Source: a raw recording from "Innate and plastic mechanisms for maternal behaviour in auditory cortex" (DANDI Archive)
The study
Virgin female mice can learn to retrieve isolated pups while co-housed with a mother and litter. The authors imaged calcium in excitatory or inhibitory neurons of the auditory cortex while playing pure tones, pup distress calls, or calls morphed in tempo, to ask how much of the cortex's sensitivity to pup calls is innate and how experience and oxytocin shape it.

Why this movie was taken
It is one of many recordings following co-housed virgins, tested for retrieval every 12 hours and imaged at baseline, first retrieval and 24 h later. This one is from the first-retrieval stage. Pure tones in half-octave steps were played, but sound times are not stored. Single grey panel: in vivo two-photon imaging of a calcium indicator (type not recorded) in excitatory neurons; a cell brightens as calcium rises with firing. The clip is an excerpt (raw frames 786-1019 of 1450), 59.14 s long, about 0.26 s per frame. A 3-frame running mean (0.8 s) blurs fast changes. Contrast is fixed, with gamma 0.7; motion and bleaching are uncorrected. Scale and orientation are unknown.

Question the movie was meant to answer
Do excitatory neurons in the auditory cortex change their calcium signal while pure tones are played, and if so which cells and when?

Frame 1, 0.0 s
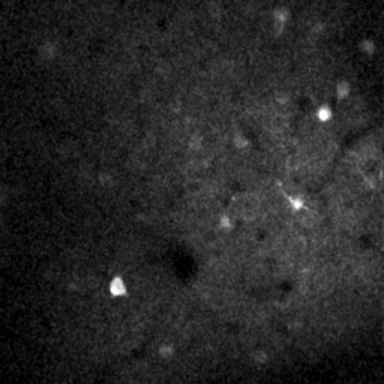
Excitatory neurons of the mouse auditory cortex lie here in a living circuit, their cell bodies scattered through neuropil, the felt of dendrites and axons that gives the diffuse haze. Dark, unlabelled gaps, including a large one near the lower-left bright cell, are probably blood vessels. In auditory cortex generally, tones reach these neurons through the thalamus and local connections, and each cell prefers certain frequencies while inhibition keeps firing sparse. Spikes open voltage-gated calcium channels; the indicator binds the calcium and brightens, then fades over roughly a second as pumps clear it. Half-octave tones therefore probe which cells are driven by which frequencies, here in a virgin female that has just begun retrieving pups.

At this moment most of the population looks quiet: about a dozen somata are only faintly above the neuropil, as expected for low resting calcium. Three cells stand out, a compact round one, an angular one beside the dark gap, and one whose signal extends into processes on opposite sides of its soma, probably dendrites. One frame cannot tell whether these three are firing or simply hold more indicator or chronically high calcium. Only rises and decays over time can settle that, and without tone times, even those cannot be tied to a sound.

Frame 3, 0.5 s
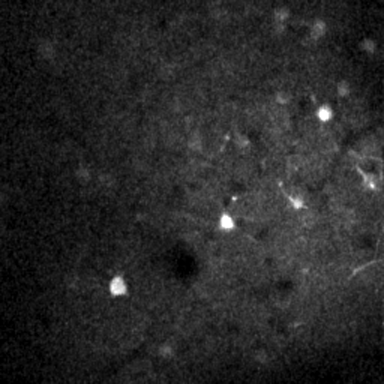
A sparse subset of the excitatory neurons becomes active together, most likely through a burst of spikes that lets calcium in through voltage-gated channels. The soma in the middle of the network, barely above the neuropil before, climbs steadily to rival the brightest cells in half a second. Thin processes near it emerge faintly and a small spot just above it brightens too, perhaps a dendrite crossing the focal plane as spikes spread back into it. A neuron at the right edge and its process, a separate neurite below it, and more weakly a soma near the top rise over the same interval.

Such shared timing suggests common input, either a tone or a spontaneous network event. A focus shift is less likely, because most other somata hold steady. The cell with two processes dims slightly, perhaps clearing calcium from earlier firing, whereas the round cell stays bright, leaving its state unresolved. The running mean blurs the exact onsets.

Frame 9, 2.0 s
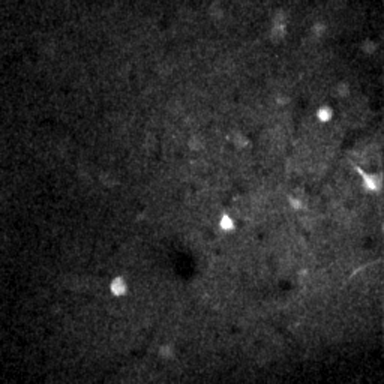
The neuron at the right edge now carries the strongest rise, with its soma and the thick process leading from it filling in together by about 1.3 s and staying bright. This fits a burst of spikes that raises calcium in the soma and a proximal dendrite. The central neuron, which rose first, holds its signal, so it either keeps firing or clears calcium slowly.

Finer processes lose their signal instead: the spot above the central soma and the thin neurites of the two-process cell fade within about a second, the curved neurite below the right-edge cell passes its peak near 1.0 s, and the two-process soma falls by about half from its starting level. Thin dendrites generally clear calcium faster than somata because they have more membrane for their volume.

A focus shift could also remove small structures, but unresponsive somata and dark gaps keep their brightness and place, so clearance is the simpler reading. The angular cell loses about a fifth of its signal and the round cell about a tenth, which suggests both may be clearing calcium from earlier firing and are not simply fixed at a high resting level. A soma near the top begins to rise by 2.0 s.

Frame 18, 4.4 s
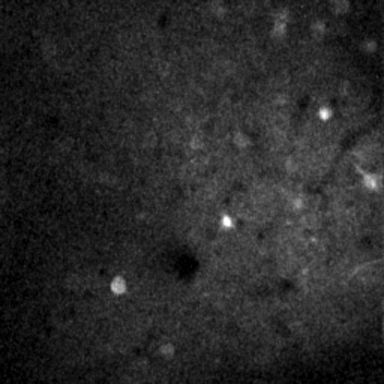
The right-edge neuron is probably clearing calcium after its burst: its soma and thick process fade gradually and are down by over two-fifths at the end, as pumps and exchangers outpace entry. The central neuron still holds a strong signal, though it has lost about a quarter, so it has probably slowed or stopped firing and clears calcium slowly.

The round and angular cells now decline too, each by about a third over the interval, the round cell mostly after 3.6 s. Both therefore look like neurons unloading calcium, which weakens a fixed high resting level as the explanation for their brightness at the start.

So many cells dimming together could mean that the imaging plane moved. Against that, unresponsive somata keep their brightness and the dark vessel-like channel and gaps stay in place, with sideways movement of less than a pixel or so. Small apparent changes in the channel are no larger than its normal flicker. Clearance after a shared period of activity is the better explanation, although a slight depth change cannot be excluded for the faintest cells. No strong new response appears, but a soma near the top starts to brighten in the last frames.

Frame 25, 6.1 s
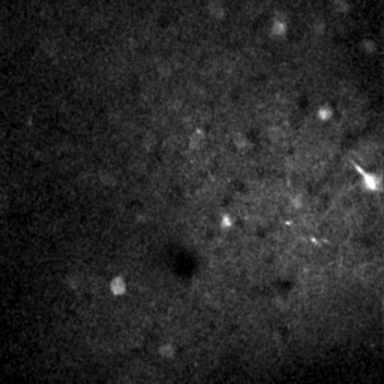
The neuron at the right edge probably fires a second burst. Its soma and proximal process begin to refill together at about 5.1 s, pass half of their rise near 5.3 s and are still climbing slowly at 6.1 s, when the soma has more than doubled. The central and round cells dim meanwhile, so no field-wide brightening explains the rise. Soma and process keep the same place and form, which favours calcium entry through voltage-gated channels over a new optical slice.

The soma near the top fires first: its signal doubles between 4.1 and 4.9 s and then holds. A small spot and a short beaded neurite between the central and right-edge neurons brighten at about 4.6 s, also before the right-edge soma. These could be active axonal boutons or dendrite pieces; their earlier start gives no support for assigning them to that neuron. Three different structures starting within about a second would fit shared input, perhaps a tone, or a spontaneous network event.

The central neuron loses signal steadily, as expected if it has stopped firing and is clearing calcium.

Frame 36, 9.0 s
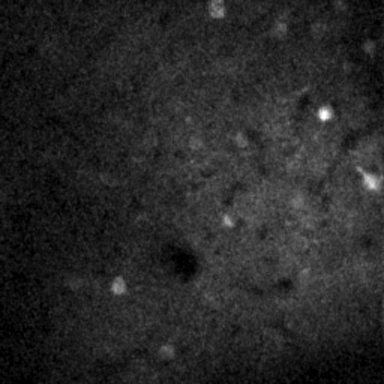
The active set turns over. The right-edge neuron stays strongly lit until about 7.4 s, with a short process just below its soma appearing at 6.9-7.2 s, probably another of its dendrites. Soma and proximal process then fade together through 9.0 s, as expected if the burst has ended and calcium is being pumped out. The beaded neurite and spots had largely faded before that, so fine processes again lose calcium sooner than the soma.

Two other neurons then become active. The soma at the top edge emerges by 8.4 s and roughly triples by 9.0 s. The round cell, which had been falling for several seconds, nearly doubles between 8.4 and 9.0 s, about 0.3 s behind it. The right-edge and angular cells dim over the same moments and unresponsive somata stay level, so neither field-wide brightening nor refocusing explains the rises. Spiking is the likely cause, and it shows that the round cell's brightness follows activity and is not only a high resting signal. Shared input, perhaps a tone, is possible but untestable here.

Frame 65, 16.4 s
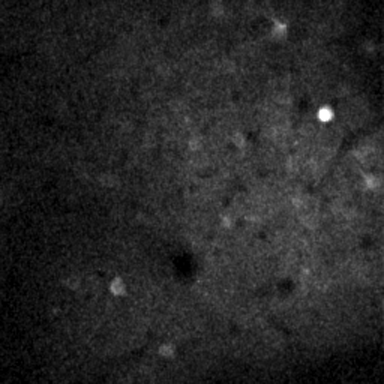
Several neurons become active again within about a second of each other. The right-edge neuron fires a third burst: it dims to 10.2 s, its soma and process rise together to a peak near 11.3 s, then both decay with a time constant of about 3 s. The angular cell brightens by about half at the same moment, the central cell rises weakly, and the round cell takes a second step from about 11.2 to 13.3 s. Such timing fits shared input, a tone or a spontaneous event. The angular cell's step also shows that it can fire, so high resting signal alone no longer describes it.

The round cell then stays bright through 16.4 s, far longer than a single short burst usually lasts, so it probably keeps firing. A thin process below it appears at 12.8-13.8 s and fades while the soma stays high, as expected of a dendrite that clears calcium faster. The soma's core is at the display limit, which hides smaller changes.

The curved neurite flares separately at 12.8 s. The top-edge soma fades after its earlier rise. From about 15.7 s the soma near the top fires again, with a process filling beside it by 16.4 s.

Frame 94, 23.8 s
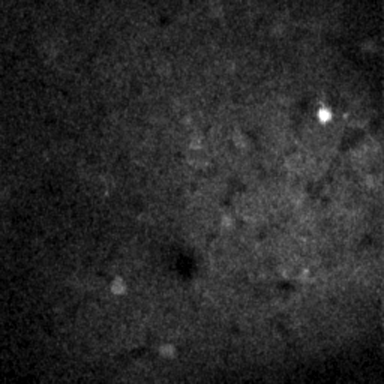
The population is settling, with two bursting neurons probably clearing calcium and little new recruitment. The right-edge neuron loses its proximal process by about 18.9 s, then its soma sinks close to the neuropil by 20-24 s with no fourth burst, as pumps outpace entry. The soma near the top holds its signal until about 19.4 s, then fades over several seconds and is nearly lost at 23.8 s, a plateau and slow decay that fit a burst prolonged by further spikes.

The curved neurite flares at 20.0 s and is gone by 22.5 s while the right-edge soma is falling, so it probably belongs to another cell. Two small spots, one just above the two-process cell's position and one farther down, also flare briefly near 18.4-18.7 s without a bright soma beside them, perhaps boutons or dendrites crossing the plane.

The round cell falls by about two-fifths to 20.4 s and then recovers most of the loss by 22 s, which favours renewed firing over one long decay. A thin process above it and a nearby spot appear at 23.8 s, perhaps dendrite filling with calcium. The angular cell keeps declining slowly, by about a third, as calcium is cleared.

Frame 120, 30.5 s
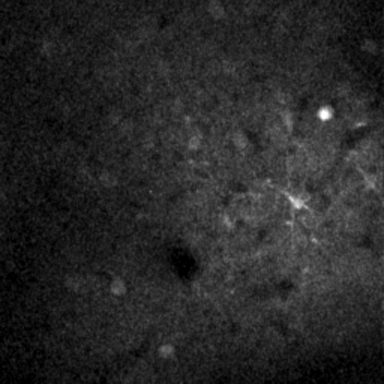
The neuron near the inner end of the vessel-like channel fires what is probably a strong burst. It lies where the two-process cell was bright at 0.0 s, and it has been close to neuropil for the last twenty seconds. Its soma is still dim at 29.4 s, yet by 30.5 s it is about four times brighter and several radiating dendrites are lit with it, as when spikes invade the dendrites and open voltage-gated calcium channels throughout the arbor. The cell has the same place and form as before, and unresponsive somata stay level, so activity explains this better than a change of depth.

Other elements join. The round cell dims to 28.2 s, then nearly doubles by 29.4 s, and a neurite beside it flares at the same moment and is fading by 30.5 s. The top-edge soma rises slightly earlier, peaks near 28.4 s and has returned to baseline by 30.5 s. The right-edge neuron and its process only begin to rise at 30.5 s. Shared input, perhaps repeated tones, could explain this grouping, though the onsets spread over about two seconds.

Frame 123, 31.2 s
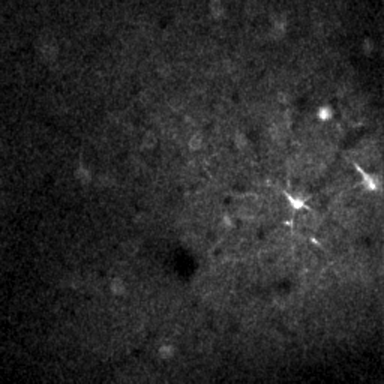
The inner-end neuron's burst is still building and has been joined by the right-edge neuron, so two excitatory cells now load calcium together. The inner-end soma and its thick proximal dendrites brighten to the display limit by 31.0-31.2 s, suggesting repeated spikes adding calcium faster than pumps remove it. Its thinner, more distant branches peak around 30.7-31.0 s and then fade, consistent with faster clearance in fine dendrites.

The right-edge soma and process rise at every step, keeping their positions, in a fourth burst. This cell lags its neighbour by about half a second. A distant soma with a thin process and the soma near the top start to brighten in step with the right-edge cell. Four cells spread across the field within a second point to shared input, perhaps a tone, or a spontaneous network event more than to a link between one pair. The round cell dims slightly, arguing against field-wide brightening.

A short neurite segment and a spot below the inner-end cell also light up, the spot beside a thin process descending from its soma. Both flared at 4.6-7 s while this soma was dim, so their owner is unclear.

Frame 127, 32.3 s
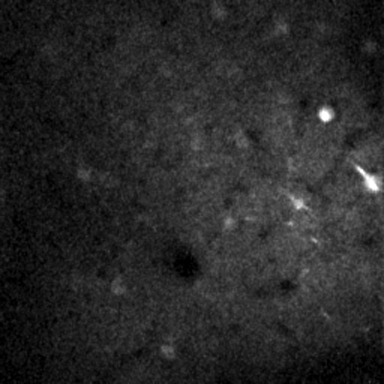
The inner-end neuron has probably stopped bursting and is clearing calcium, while its right-edge neighbour stays loaded. Its soma falls at every step from 31.2 s to little more than half, and its finest branches are lost by 31.7 s, before the soma and thick dendrites. That order fits faster extrusion in thin dendrites. The short segment and small spot below it fade at the same time, but because they have also been active when this soma was dim, shared fading does not prove that they are its dendrites.

The right-edge process peaks at about 31.7 s and its soma only at about 32.2 s, near the display limit, and the round cell also strengthens. Overall dimming therefore cannot explain the decay, and the two bursts end at different times, so any shared input did not impose a common duration.

The distant soma and the soma near the top, which rose with the right-edge cell, peak near 31.7 s and fade, the distant soma losing its thin process first. Their responses were weak and brief. A faint neurite far below becomes visible at the end, through activity or by entering focus.

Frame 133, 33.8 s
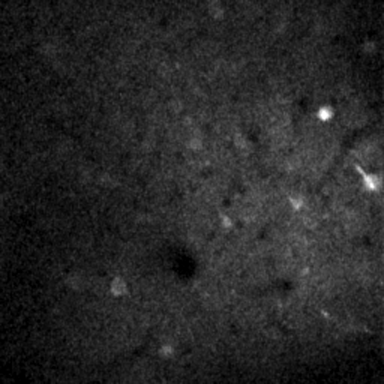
Both recently active excitatory neurons now appear to be clearing calcium. The inner-end neuron keeps fading. The short segment and spot below it are nearly gone by 33.0 s, while its soma and one proximal dendrite linger. The right-edge neuron starts to decline from about 32.5 s: its process loses about half its signal while the soma loses about a quarter, consistent with faster extrusion from the thinner compartment. It therefore peaked about one second after its neighbour.

A thin neurite far below brightens briefly around 33.0 s, apart from any bright soma. In the last quarter second the soma beyond the large dark gap begins to brighten. This is the angular cell that was bright at the start and has since sunk almost to the neuropil, so it may be starting to fire, though one small step cannot settle that. Unresponsive somata stay level, so neither change looks like refocusing. The round cell remains bright, with only slight dimming, so its calcium is still high.

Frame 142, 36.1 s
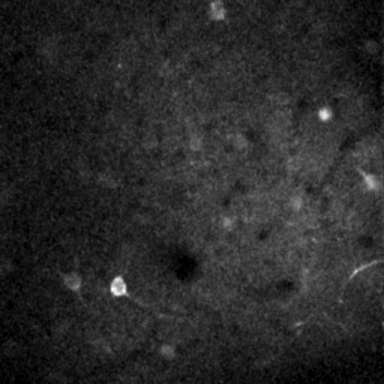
A new group of excitatory neurons probably becomes active as the right-edge neuron finishes clearing its fourth burst. The angular cell beyond the large dark gap, almost lost by 32 s, more than triples by 34.5 s, holds until about 35.5 s, then doubles again by 36.1 s as a long thin process fills beside it. Its bright rim around a dimmer centre suggests indicator excluded from the nucleus. Two separate steps without a change in soma outline favour two bouts of spiking. They also show that this cell's brightness at the start was most likely calcium from earlier firing, not a high resting signal.

Within about 0.4 s of the second step, the curved neurite below the right-edge cell and the top-edge soma rise first, followed by the angular cell's outer partner with its fine processes. Such synchrony fits shared input, perhaps a tone, or a spontaneous network event. The right-edge and round cells dim meanwhile, ruling out field-wide brightening, and unresponsive somata stay level, which argues against refocusing. The curved neurite again behaves independently of the right-edge soma.

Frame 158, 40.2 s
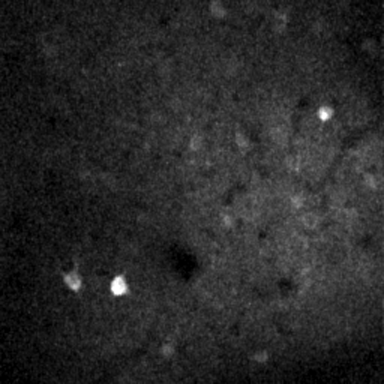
The angular cell completes a strong, long-lasting calcium rise, probably from sustained spiking. Its soma reaches the display limit by 36.9-37.4 s, hiding its dimmer centre, and only from about 39 s does it visibly dim. Its long thin process fades by 38.1 s and a short upper one shortly after, while the soma stays full, as faster clearance in thin dendrites predicts.

The cells that rose with it do not follow its course: the curved neurite is gone by 38.1 s, the top-edge soma fades and the outer partner loses half its signal, so any shared input was brief. The right-edge neuron sinks almost into the neuropil, its fourth burst cleared.

A second group then fires. A soma near the bottom flares from about 39 s, and by 40.2 s the outer partner has tripled and the round cell more than doubled, rising in step within the same half second despite lying far apart. The image shifts sideways by about a pixel here, but the angular cell between them dims and unresponsive somata hold steady, so new spiking is much more likely than refocusing.

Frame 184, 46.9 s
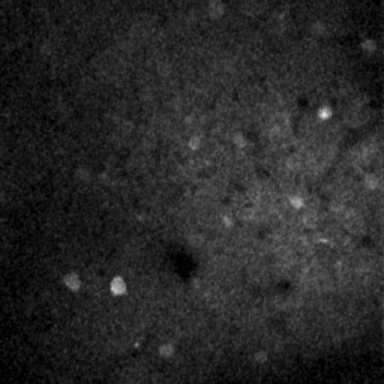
Activity passes to different cells while the strongly loaded ones clear calcium in stages. The outer partner peaks near 41 s and the round cell near 41.7 s, and both then decline. The angular cell and its partner dip, recover slightly together at about 43-43.7 s, then fall to roughly half of that level by 46.9 s. The pause suggests a further brief bout of spiking shared by the pair, not one smooth decay.

The inner-end neuron fires again, more weakly than at 30.5 s. Its soma brightens gradually from about 42.5 s, shows short proximal processes at 44.5-45.8 s, peaks near 45.8 s and has begun to fade by 46.9 s. Meanwhile the soma near the bottom and the neurite beside the round cell flare together, both half risen at 44.2 s and peaking at 44.7 s. A soma near the upper right roughly doubles by 45.5-46 s. These distant elements starting within about two seconds again suggest shared input, perhaps a tone, or spontaneous network activity.

At 46.9 s the short segment below the inner-end neuron starts to brighten as that soma fades. The curved neurite and the right-edge soma stay dim.

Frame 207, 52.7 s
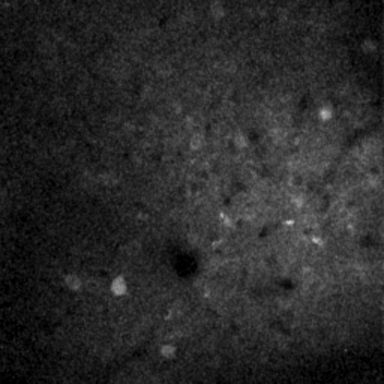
Neurites become active together while the somata nearby stay quiet or keep clearing calcium. The short segment below the inner-end neuron brightens to about 47.9 s, joined by the small spot above it and, by 48.9 s, by thin branches around the inner-end soma. All are nearly lost by 50.7 s. At 52.2-52.7 s segment and spot brighten again, followed within about 0.3 s by a spot beside the central soma. The inner-end soma falls through the first flare and stays flat in the second, and the curved neurite rises only faintly at 52.7 s.

Segment and spot have now lit together four times, at 4.6-7, 31, 48 and 52.7 s, and only once with a burst in the inner-end soma. They are therefore probably one process of an excitatory neuron whose soma lies outside this plane. Local dendritic calcium entry is another possibility, but in layer 5 visual cortex only about 1% of tuft events lacked a somatic one (PMC6974354).

The angular cell, its partner and the round cell dim to about 51-52 s, consistent with clearance, and the angular and round cells then recover slightly as the second flare begins.

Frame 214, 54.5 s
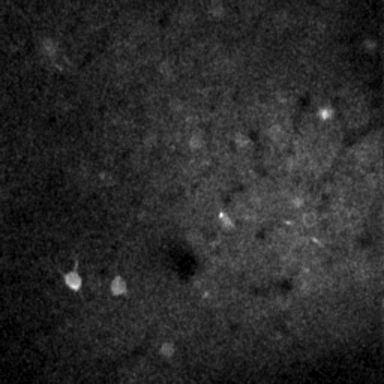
One excitatory neuron of the pair beyond the large dark gap, the one farther from the gap, probably fires a strong burst. Its ring-like soma is still dim at 53.0 s, its upper process appears faintly at 53.3 s, and soma and process are bright by 53.8 s and peak around 54.2-54.4 s, about fourfold above 53.0 s. This fits spikes opening calcium channels in the soma and proximal dendrite together. Its angular partner holds nearly level over the same time, so the drive is cell-specific and not field-wide.

A faint soma far from the pair, with a thin process, emerges at almost the same moment and stays visible. Unresponsive somata do not change, so it probably shares the input and has not merely come into focus.

The short segment and spot below the inner-end neuron lose about half their signal within a second and a half, as calcium clears. The spot beside the central soma brightens until 53.2 s and then holds, so it probably belongs to a different neuron that is still being driven.

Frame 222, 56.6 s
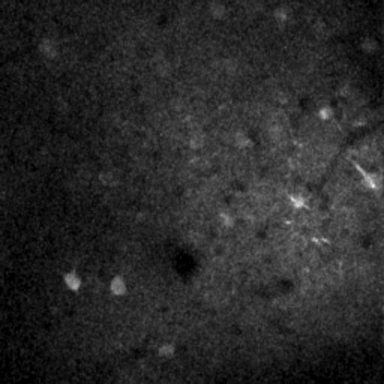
The right-edge neuron probably fires a fifth burst, and the inner-end neuron joins it. The right-edge soma emerges faintly at 55.6 s, and its process fills by 55.8 s and brightens through 56.6 s, as calcium enters both compartments. The inner-end soma rises later, from about 56.3 s, with short dendrites clear by 56.6 s. At 30.5 s the same pair rose together with the inner-end cell leading. The reversed order of onset argues against one cell always driving the other and fits shared input, perhaps a tone, though both soon climb steeply together.

The short segment below the inner-end neuron starts to brighten at about 55.8 s, before that soma, and gains a second piece by 56.6 s. Starting ahead of the soma is not what a dendrite filled only by that cell's back-propagating spikes would do, so it may belong to another cell with the same input; ownership remains open.

Elsewhere the burst in the pair's outer neuron is clearing, its process fading before its soma, and the spot beside the central soma fades too. A soma near the top and fine neurites near the round cell appear by 56.6 s, probably recruited in the same event.

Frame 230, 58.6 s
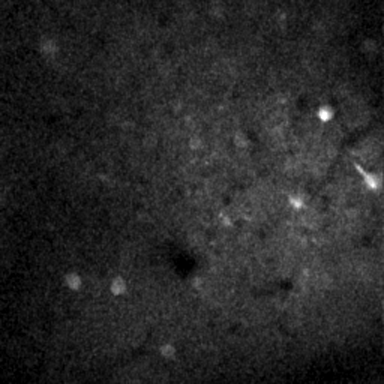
The round cell probably begins a new burst as the inner-end neuron finishes its own. The round soma is nearly steady until 57.8 s, then doubles by 58.6 s. The inner-end soma peaks around 57.3 s and loses about two-fifths of its signal over the rest of the interval, so drive is again cell-specific and no field-wide brightening is at work. The right-edge soma keeps filling until about 57.5-57.8 s and then loses about a fifth, with its process falling faster, so its calcium outlasts its neighbour's, as at 31-33 s.

A small soma-like body beside the large dark gap flares with a thin process between 57.0 and 57.6 s, then loses about half its signal by 58.6 s. The two somata beyond the gap show no matching jump, so this is probably another neuron or dendrite briefly active, about half a second after the right-edge and inner-end cells.

The segment and spot below the inner-end neuron fade from about 57.0 s, while that soma is near its peak. Fine dendrites clear calcium faster, and these pieces may also belong to another cell.

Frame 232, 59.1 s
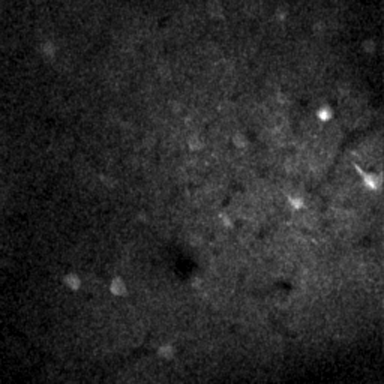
The three loaded excitatory neurons are at different stages, and no new cell clearly joins them in this last half second. The round cell stops brightening and dips by about a tenth, so the firing behind its latest jump was probably brief. The inner-end neuron keeps clearing calcium slowly, while the right-edge soma holds and its process loses about a fifth, again the faster loss expected of the thinner compartment.

A short dendrite on the inner-end soma looks sharper even as the soma dims. With no rise in the soma, this is not evidence of new firing and may reflect a slight shift.

Across the clip, the right-edge, inner-end and round cells and the pair beyond the gap changed most convincingly. Each kept its own schedule and duration, yet several rises began within the same second in cells far apart. That fits sparse, cell-specific firing with some common drive, but without tone times these rises cannot be called tone responses.

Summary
Excitatory neurons in auditory cortex receive tone-related input through the thalamus and local circuits. Spikes admit calcium, which brightens the indicator until pumps clear it. Here a few cells changed strongly, with different durations, while most stayed faint.

The right-edge neuron probably fired bursts near 1, 5, 11, 31 and 56 s. The inner-end neuron is the two-process cell that was bright and fading at 0.0 s; it rose again near 30.5, 44-46 and 56.5 s. The round cell rose near 9, 11-13, 29, 40 and 58 s. The angular cell beyond the large dark gap lost nearly nine-tenths of its starting signal by 32 s, with a small rise at 11 s, then loaded in two steps at 34 and 36 s. Its outer partner rose near 36, 40 and 54 s. A soma near the top rose near 2, 4.5, 16 and, weakly, 31 s, and the top-edge soma near 8.5, 28 and 36 s. Fine processes usually lost calcium before somata.

The plane moved sideways by about a pixel, and unresponsive somata varied by only about a tenth, so drift cannot explain rises of two- to tenfold. It may still affect the faintest neurites.

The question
Partly answered. Excitatory neurons do change their calcium signal during the tone recording. The strongest rises are the right-edge cell (0.5-1.5, 5.1-6.9, 10.3-11.3, 30.5-32.2 and 55.6-57.8 s), the inner-end cell (30.2-31.2 and 56.3-57.3 s), the central cell (0-1 s), the angular cell (33.8-34.5 and 35.8-37.8 s), its outer partner (35.8-36.3, 39.6-41 and 52.7-54.4 s) and the round cell (8.4-9.2, 11.2-13.3, 28.2-29.4, 39.6-41.7 and 57.8-58.6 s). Neighbours often held steady or dimmed meanwhile, ruling out field-wide brightening. Tone times are missing, so no rise can be called a tone response, nor can tuning or any link to retrieval be judged.

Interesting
1. Rises across the field began together more often than chance allows, clearest near 0.5, 31, 36, 53 and 56.5 s, whereas unresponsive patches showed no such grouping. Shared sound input or spontaneous network events could cause it. I am fairly confident of the grouping, not of its cause: it also occurs in two other tone recordings and in this mouse during pup calls. Onsets here also tended to recur about every 4.3 s, but the other recordings did not share that rhythm, so confidence is low. Stimulus times, or a silent block, would test it.

2. A short segment and a spot below the inner-end neuron flared together near 5-6, 31, 48, 53 and 56.5 s, but only twice with a strong rise in that soma, and stayed dark during its rise at 44-46 s. They are probably one process of a cell outside the plane; local dendritic calcium entry is less likely, since soma-free tuft events were rare in layer 5 visual cortex (PMC6974354). The curved neurite flared separately, near 1, 12.8, 20 and 36 s, and is likewise not tied to a visible soma. I am confident of the shared timing, not of the owners. Volume imaging with sparse labelling would trace them.

3. Cells cleared calcium at different rates: the signal fell with a time constant of about 2 s in the inner-end soma, 3 s in the right-edge soma and 7 s in the angular cell. Sustained firing, slow extrusion or strong indicator buffering could explain the slow cell. The angular cell also showed a small second rise near 43 s, which favours continued firing. Targeted electrical recording during motion-corrected imaging would separate these.

